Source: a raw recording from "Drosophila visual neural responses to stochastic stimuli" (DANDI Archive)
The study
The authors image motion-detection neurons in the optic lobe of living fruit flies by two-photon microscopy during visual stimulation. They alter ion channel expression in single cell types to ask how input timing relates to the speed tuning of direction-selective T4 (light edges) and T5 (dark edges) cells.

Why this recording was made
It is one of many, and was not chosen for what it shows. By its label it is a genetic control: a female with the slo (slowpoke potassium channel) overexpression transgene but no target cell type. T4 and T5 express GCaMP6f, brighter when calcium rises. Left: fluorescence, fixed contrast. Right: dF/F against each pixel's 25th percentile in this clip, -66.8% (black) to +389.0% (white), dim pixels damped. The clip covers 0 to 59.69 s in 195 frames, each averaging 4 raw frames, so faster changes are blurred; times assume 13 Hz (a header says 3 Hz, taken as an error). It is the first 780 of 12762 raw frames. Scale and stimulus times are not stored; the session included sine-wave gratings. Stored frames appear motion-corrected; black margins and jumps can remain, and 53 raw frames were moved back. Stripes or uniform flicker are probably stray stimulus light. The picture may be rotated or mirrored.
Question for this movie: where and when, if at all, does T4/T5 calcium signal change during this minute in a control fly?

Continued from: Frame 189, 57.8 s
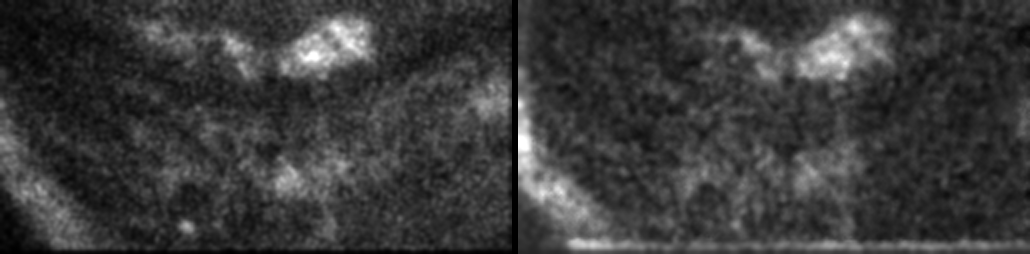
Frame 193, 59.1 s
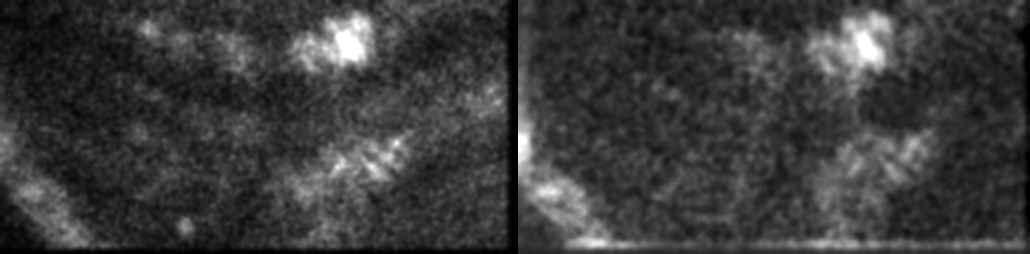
The active zone in the upper T4/T5 band now travels rather than only growing. Through 58.2 and 58.5 s the group has two high-calcium cores, one at each end. By 58.8 s the far end reaches the top of the dF/F range while the near end declines, and at 59.1 s a compact far-end peak remains as the first patch sinks to a weak haze. Rise ahead and fall behind is what a pattern crossing neighbouring receptive fields would produce, though travelling spontaneous activity is not excluded.

In the lower band, the weaker response shifts the same way from 58.2 to 58.8 s, then a streaked cluster further along switches on within about 0.3 s, in raw fluorescence too, probably several fine branches or terminals. The two bands are therefore advancing together, as terminals of different layers in one retinotopic column might. A faint strand between them may be a connecting neurite. Sharper thin processes at 59.1 s suggest a focus change, which may exaggerate the lower onset.

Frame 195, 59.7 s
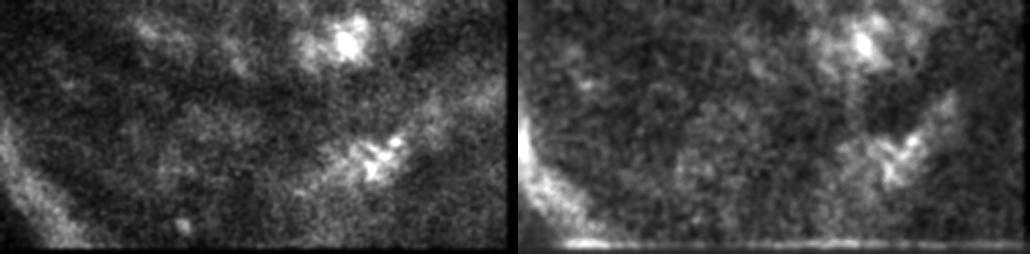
The lower T4/T5 band takes over as the growing part of the response, while the upper band holds its peak and begins to decline around it. The streaked lower cluster gains calcium through 59.4 s and by 59.7 s is concentrated in a few bright branches or terminals, with a weaker tail reaching further along the band as the haze behind thins. This sustained growth, in raw fluorescence too, favours real drive over the focus change I suspected.

In the upper band the peak shrinks but stays in place, so its travel has paused, although weak signal appears just beyond it. Continued advance in both bands would fit a pattern crossing retinotopic positions, but coordinated spontaneous activity remains possible. Faint rises on the opposite side at 59.7 s are too brief to interpret.

The clip ends mid-response. Over this minute, calcium in this control fly rose in local, intermittent bouts; without stimulus times, these cannot be assigned to gratings.

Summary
T4 and T5 neurites compare light-edge and dark-edge inputs from neighbouring points in the eye and carry direction signals to the lobula plate; GCaMP6f reports their calcium. Here small groups of branches or terminals activated in bouts while most of the neuropil stayed near baseline. A lower cluster was active at 0.0 s and nearly quiet by 1.2 s. Bouts then ran from about 7.7 to 14.5 s, 23.7 to 28.6 s, 31.7 to 35.7 s and 45.8 to 52 s, with a small local event from 52.6 to 53.8 s and a response from 56.0 s that was unfinished at 59.7 s. Activity often travelled: away from the corner band at 11.4 to 13.8 s, 23.7 to 25.8 s and 56.3 to 59.7 s, and toward it at 32.3 to 34.2 s, with sites ahead rising as those behind fell. Rapid falls fit drive ending, followed by calcium clearance and GCaMP6f unbinding. Other control flies respond on nearly the same timetable, and their sweeps near 12, 24 and 33 s run in the same directions, so most of this activity is probably driven by visual edges crossing neighbouring receptive fields.

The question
Yes, locally and intermittently. The best evidence is the sweep at 11.4 to 13.8 s with the lower patch at 12 s, the middle-band patch from 24.6 to 26.8 s, the upper band at 32.9 to 33.5 s and the reversed sweep that follows, the edge and branched clusters at 49.5 s, and both bands from 56.9 to 59.7 s, with raw fluorescence and dF/F agreeing. Local activity was nearly absent from 14.8 to 22.8 s and 37.5 to 42.8 s. The widespread patterns at 30.8 and 36.3 s were mainly displacement. The shared timing makes spontaneous activity an unlikely cause of the main bouts, but the event at 52.9 s has little counterpart in the other controls. What was on the screen remains an inference. In comparable work, T4/T5 sessions began with light and dark edges moving in four directions (PMC13211874), and single sweeps fit edges better than gratings. No effect of slo can be judged from this control alone.

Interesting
First, the lower cluster active at 0.0 s returns in nearly the same place and shape at 12 and 59.7 s (spatial correlation 0.73 to 0.92), and an upper-band site peaks at both 33 and 59 s. The same branches probably respond repeatedly (fairly confident). Repeated local bars or spots, with single-cell labelling, could map their receptive fields.

Second, an even floor, similar in absolute size in dim and bright tissue, rises during the bouts near 8 to 12, 32 to 34 and 57 s and falls around 20 to 25 and 45 to 50 s, in other flies too. It is probably stray screen light. The screen may therefore have brightened and then darkened twice, with light and dark edges first in one direction and then in the other (moderate confidence). The stimulus log would settle this.

Third, the curved corner band responds near 12, 34 and 57 to 60 s, when the floor rises, but little near 24 to 26 and 45 to 48 s, when it falls. Most other flies with a similar strip show large peaks near 12 and 34 s and small ones at the other two times. It may be the proximal medulla layer holding T4 dendrites, which would respond to light edges only, while the lobula plate bands carry both T4 and T5 (a guess). A neuropil marker or T4-only GCaMP6f would test it.

